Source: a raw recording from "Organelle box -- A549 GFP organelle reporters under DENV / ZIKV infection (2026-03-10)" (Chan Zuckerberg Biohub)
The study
Live A549 human lung adenocarcinoma cells, each well carrying one GFP-tagged organelle marker (NPM1, H2BC21, ACTB, SLC3A2 or G3BP1), were imaged in 3D every 6 h on a spinning-disk confocal, in two uninfected wells, a Dengue-infected well and a Zika-infected well.

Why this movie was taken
It is one of 16 Zika fields (well D5) with the G3BP1 marker, in a collection comparing organelle reporters across infection conditions; it was not selected for what it shows and may be uneventful. Left panel: GFP-tagged G3BP1, a marker for stress granules, as a maximum projection that may not span the cells' whole depth (gamma 0.7, fixed contrast; brightest parts can saturate). Right panel: label-free phase of the same field, one plane, reconstructed from brightfield. Scale 0.353 µm per pixel. Only 4 frames, at 0, 6, 12 and 18 h after the first; filming began a few hours after virus was added, exact delay and dose not given. No channel reports which cells are infected. Cells can move, divide or detach unseen between frames. No bleaching, drift or focus correction was added.

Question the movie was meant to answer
Does the distribution or brightness of G3BP1, or the cells' appearance in phase, change over 18 h in the Zika-infected well, and in which cells?

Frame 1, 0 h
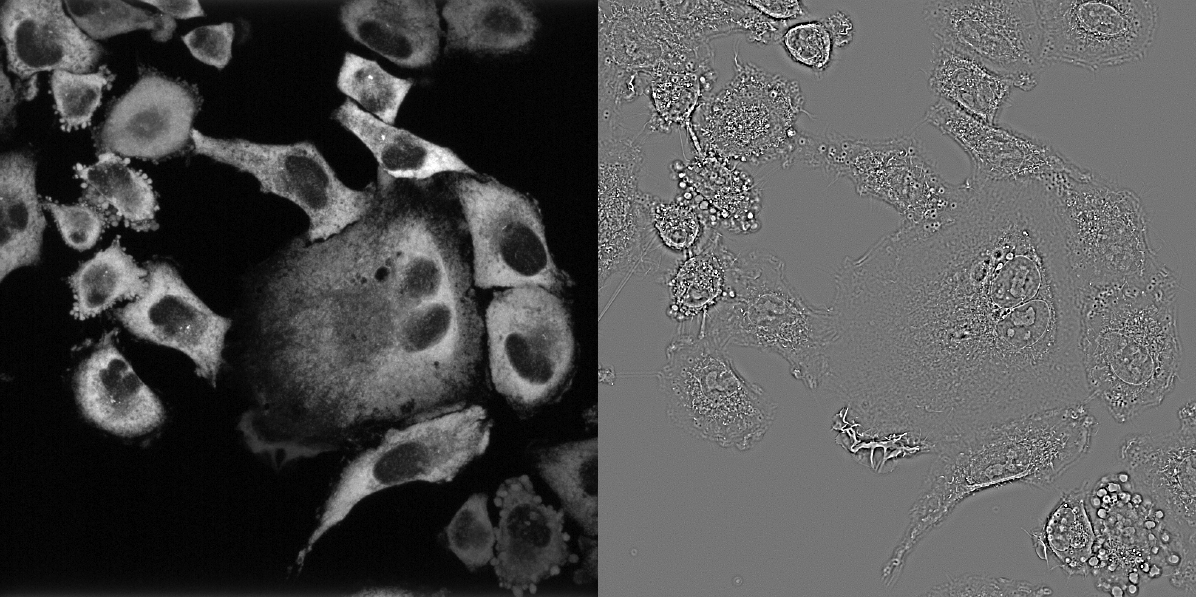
G3BP1 is an RNA-binding protein that normally stays dissolved in the cytoplasm. When stress stalls translation initiation, mRNAs run off polysomes and G3BP1 condenses with them into stress granules. Zika replicates on ER membranes, and its double-stranded RNA can activate PKR, a kinase that triggers this arrest. It can also activate RNase L, which cuts host mRNA; in A549 cells given synthetic double-stranded RNA, that enzyme produces smaller, rounder G3BP1 bodies instead of stress granules [PMC7008361]. In other work Zika often blocks granule assembly: only about 10% of infected A549 cells held stress granules at 24 h [PMC10830107]. An infected cell therefore need not show granules. The experiment asks which outcome appears here.

For now most cells look unstressed by this measure: G3BP1 fills the cytoplasm diffusely and is largely excluded from nuclei. Several cells, including two left of the giant cell and two in the chain above it, hold one or a few bright spots beside or over the nucleus. Cells in uninfected wells of the experiment carry similar isolated spots, so these do not indicate a response to virus. The giant cell has two nuclei, probably from failed cytokinesis or fusion. It is spread very thin, so G3BP1 dims toward its margin, and rounded vacuoles or droplets near its nuclei exclude the protein.

Several small, contracted cells in the left-hand cluster and one of a pair at the lower right are covered in blebs in both channels, which suggests cortical contraction. Cells in an uninfected well bleb in the same way at this time, so blebbing neither marks infection nor, by itself, shows death.

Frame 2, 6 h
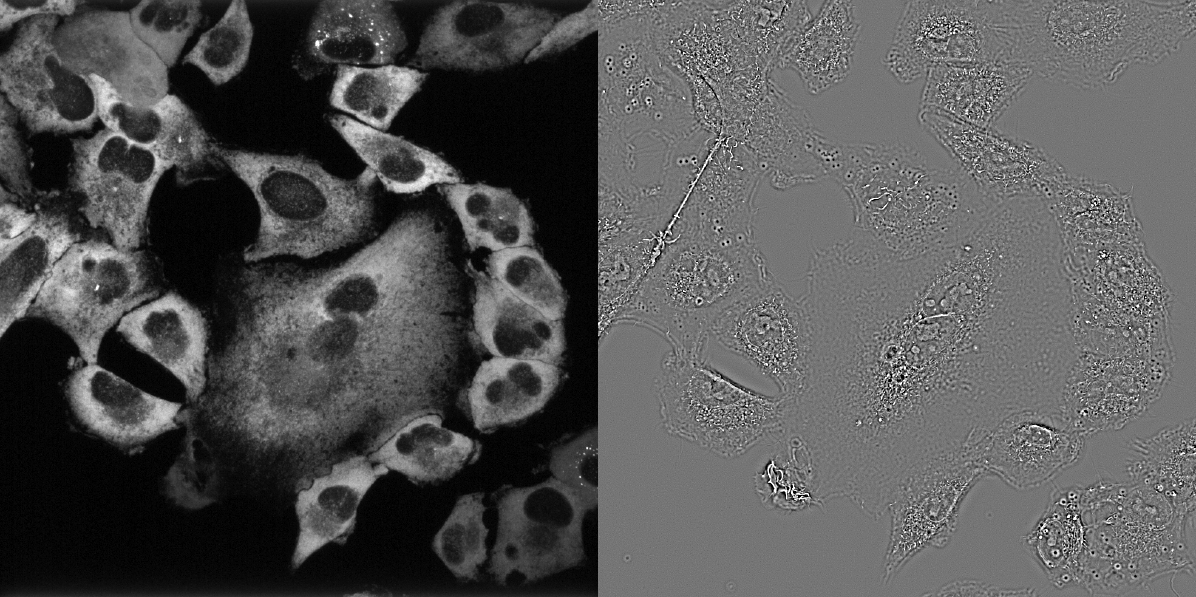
One cell at the top of the field, above the chain leading to the giant cell, has now condensed G3BP1: the protein, diffuse there at 0 h, sits in many bright cytoplasmic puncta against a slightly dimmer background, as expected if it came from the soluble pool. A cell at the lower right edge shows a few similar puncta. Most others stay diffuse, with at most one or two spots, so the response is confined to individual cells. The puncta are probably stress granules from stalled translation or the bodies that form when RNase L degrades mRNA; G3BP1 alone does not separate them. Zika RNA sensed by PKR or by the RNase L pathway could explain either. Cells filled with puncta are absent from the uninfected fields examined, which makes ordinary culture stress less likely without excluding it.

The rest of the population looks to be growing. Two large cells beside the giant cell have been replaced by four smaller ones, and the elongated cell below it by two, most simply by division, though mitosis itself fell between frames. The blebbing cells on the left and at the lower right have apparently spread and lost most of their blebs, which fits recovery after division or reattachment rather than death.

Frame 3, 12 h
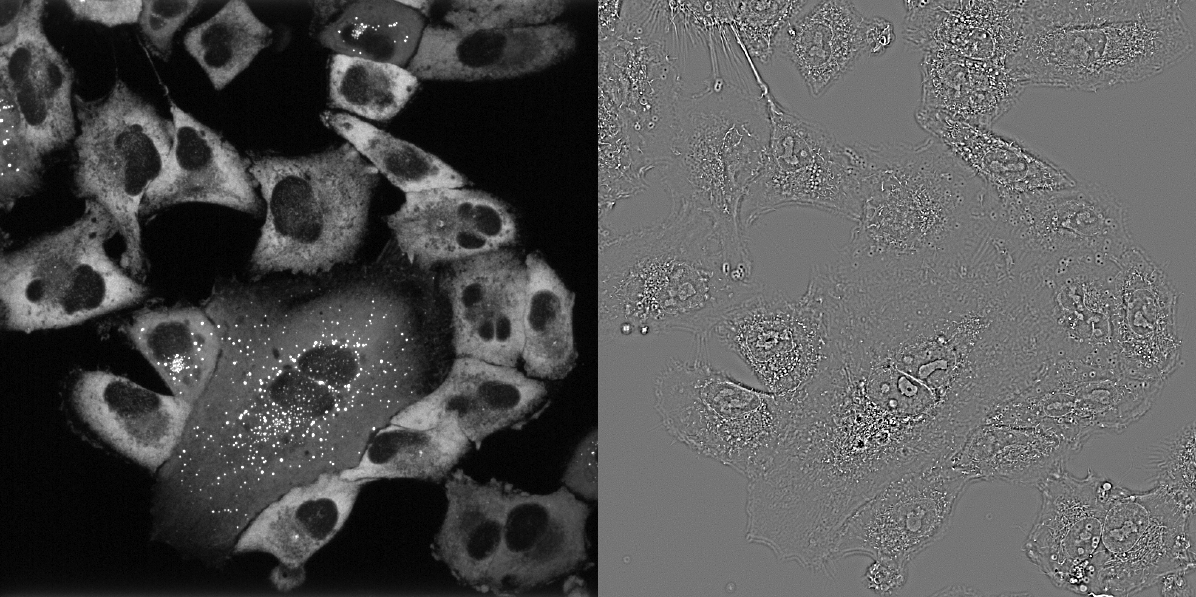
G3BP1 condensation has spread to more cells. The giant binucleate cell, diffuse at 6 h, now holds a few hundred puncta, mostly about 1 µm across or less and densest around its nuclei. Its remaining soluble pool looks smoother, and its brightest cytoplasm has dimmed by roughly a fifth, although the cell-wide level has hardly changed. The triangular cell against its left flank has responded more strongly, with puncta packed tightly beside its nucleus and a soluble pool about a third dimmer than at 6 h. That loss points to redistribution of existing protein, while a change in cell thickness could contribute. A cell at the left edge also holds puncta. The top cell's puncta are now fewer and gathered near the nucleus, perhaps through coalescence or microtubule-based transport, and the cell at the lower right edge keeps a few.

Delayed, cell-by-cell onset fits infections reaching a double-stranded RNA level that activates PKR or RNase L, and the adjacent pair could reflect local viral spread, but neither is shown. The small, round puncta would suit RNase L bodies as well as stress granules. Puncta may also come and go between frames. Other neighbours stay diffuse, which argues against a well-wide stress, yet could include infected cells in which Zika blocks assembly. In phase, the cells with puncta remain attached and spread, so this is not overt death.

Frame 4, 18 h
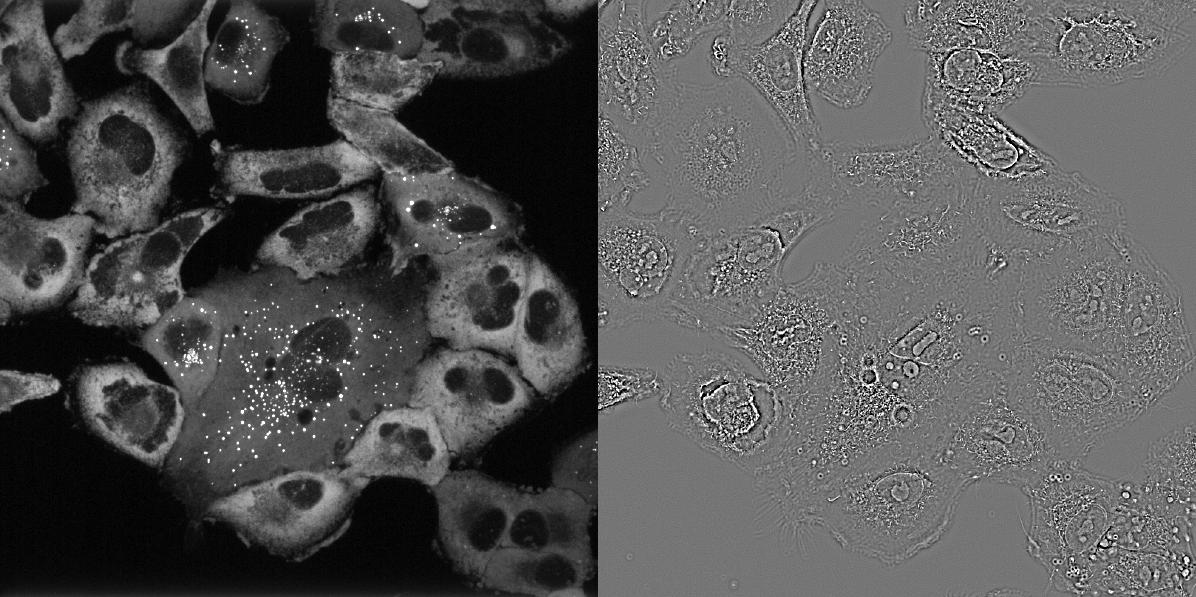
Two more cells have condensed G3BP1, while those that already held puncta still do. A cell at the top and one on the giant cell's upper right flank, both essentially diffuse at 12 h, now hold bright puncta in a dimmer soluble pool. The giant cell and its triangular neighbour remain full of puncta, suggesting a sustained response, although puncta could have dissolved and reformed between frames. The triangular cell's soluble G3BP1 stays at its lowered 12 h level, so no further net loss to the puncta is evident.

Several cells without such puncta have changed differently: broad, ragged zones beside their nuclei now exclude G3BP1, clearest in the cells to the left and lower left of the triangular cell and in one beside the granule-bearing cell at the top. Phase shows a sharply outlined region around the nucleus in the last two. Zika is known to remodel ER into a compartment beside the nucleus, often ring-shaped [PMC13517270], and can cause vacuolation, so these may be infected cells with condensation blocked, but non-viral ER swelling or vacuolation could look similar.

The two chain cells above the giant cell, the brightest for G3BP1 at 0 h, have changed too. Their G3BP1 has dimmed and turned patchy, the nucleus no longer stands out from the cytoplasm, and phase now outlines nuclei and cell edges sharply. They may be becoming sick or losing cytoplasmic protein, perhaps as a cytopathic effect, although rounding up or a shift in height could contribute. None of these phenotypes identifies infection here.

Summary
G3BP1 is normally soluble in the cytoplasm and condenses with untranslated mRNA into stress granules when translation initiation stalls; in A549 cells it also enters smaller bodies when RNase L degrades mRNA [PMC7008361]. At 0 h nearly all cells kept it diffuse, apart from a few spots like those in uninfected cells. By 6 h one cell at the top had filled with bright puncta, and a cell at the lower right edge held a few. By 12 h the giant binucleate cell carried a few hundred, and its triangular neighbour and a left-edge cell had also responded. By 18 h two more cells had joined, while the earlier responders still had puncta. The soluble pool fell by about a third in the triangular cell as its puncta appeared, consistent with condensation of existing protein; in the giant cell the fall was small.

Meanwhile the population grew, probably by division between frames, and the blebbing cells spread out. By 18 h several cells without such puncta had developed ragged perinuclear zones that exclude G3BP1, and two cells in the chain above the giant cell had dimmed and become sharply outlined in phase. PKR or RNase L sensing of Zika RNA could explain the puncta, and viral ER remodelling the zones, but neither cause is shown.

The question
Partly answered. G3BP1 distribution clearly changes, but in a minority of cells: the top cell and a lower-right edge cell (6 to 18 h), the giant cell, triangular neighbour and left-edge cell (12 and 18 h), and two further cells (18 h). Most others stay free of multiple puncta. Phase shows no widespread death. Its clearest changes come at 18 h: sharp perinuclear outlines in the cell to the lower left of the triangular cell and one at the upper right, matching G3BP1 exclusion there, and sharp nuclear and cell outlines in the two dimmed chain cells. Three fields from the two uninfected wells contain no puncta-filled cells or ragged zones over the same 18 h, whereas two more fields of the Zika well develop both. The changes therefore go with the infected well in this sample. With one Zika well and no infection marker, a well effect is not excluded and the infected cells remain unidentified.

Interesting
First, puncta and large perinuclear exclusion zones seem to occur in different cells at 18 h. They could be alternative outcomes of infection, with condensation blocked where replication compartments are extensive. Confidence is low, with few cells. Staining for double-stranded RNA, viral envelope and an ER marker after imaging would test it.

Second, the brightest cells at 0 h, in the chain, formed no obvious granules and had dimmed by 18 h, whereas both the dim giant cell and its brighter triangular neighbour condensed G3BP1. In another Zika field the brightest cell filled with puncta. Tagged-protein abundance alone therefore probably does not set onset, although cell thickness confounds brightness. Single-cell tracking, with phospho-eIF2α staining and PKR knockout, would test for upstream signalling; eIF2α phosphorylation is the step by which PKR stalls initiation.

Third, the puncta may not all be stress granules. A549 cells given synthetic double-stranded RNA form only RNase L bodies unless RNase L is removed [PMC7008361], yet about 10% of Zika-infected A549 cells held stress granules, nearly all with phosphorylated eIF2α [PMC10830107]. The giant cell's small, round puncta fit either. Staining for TIA1, which is less enriched in RNase L bodies, and RNase L knockout would distinguish them. The multiple rounded, G3BP1-excluding compartments in cells right of the giant cell are a poorer lead: uninfected cells show them too, so they are probably lobed or multiple nuclei of this line rather than an effect of infection.

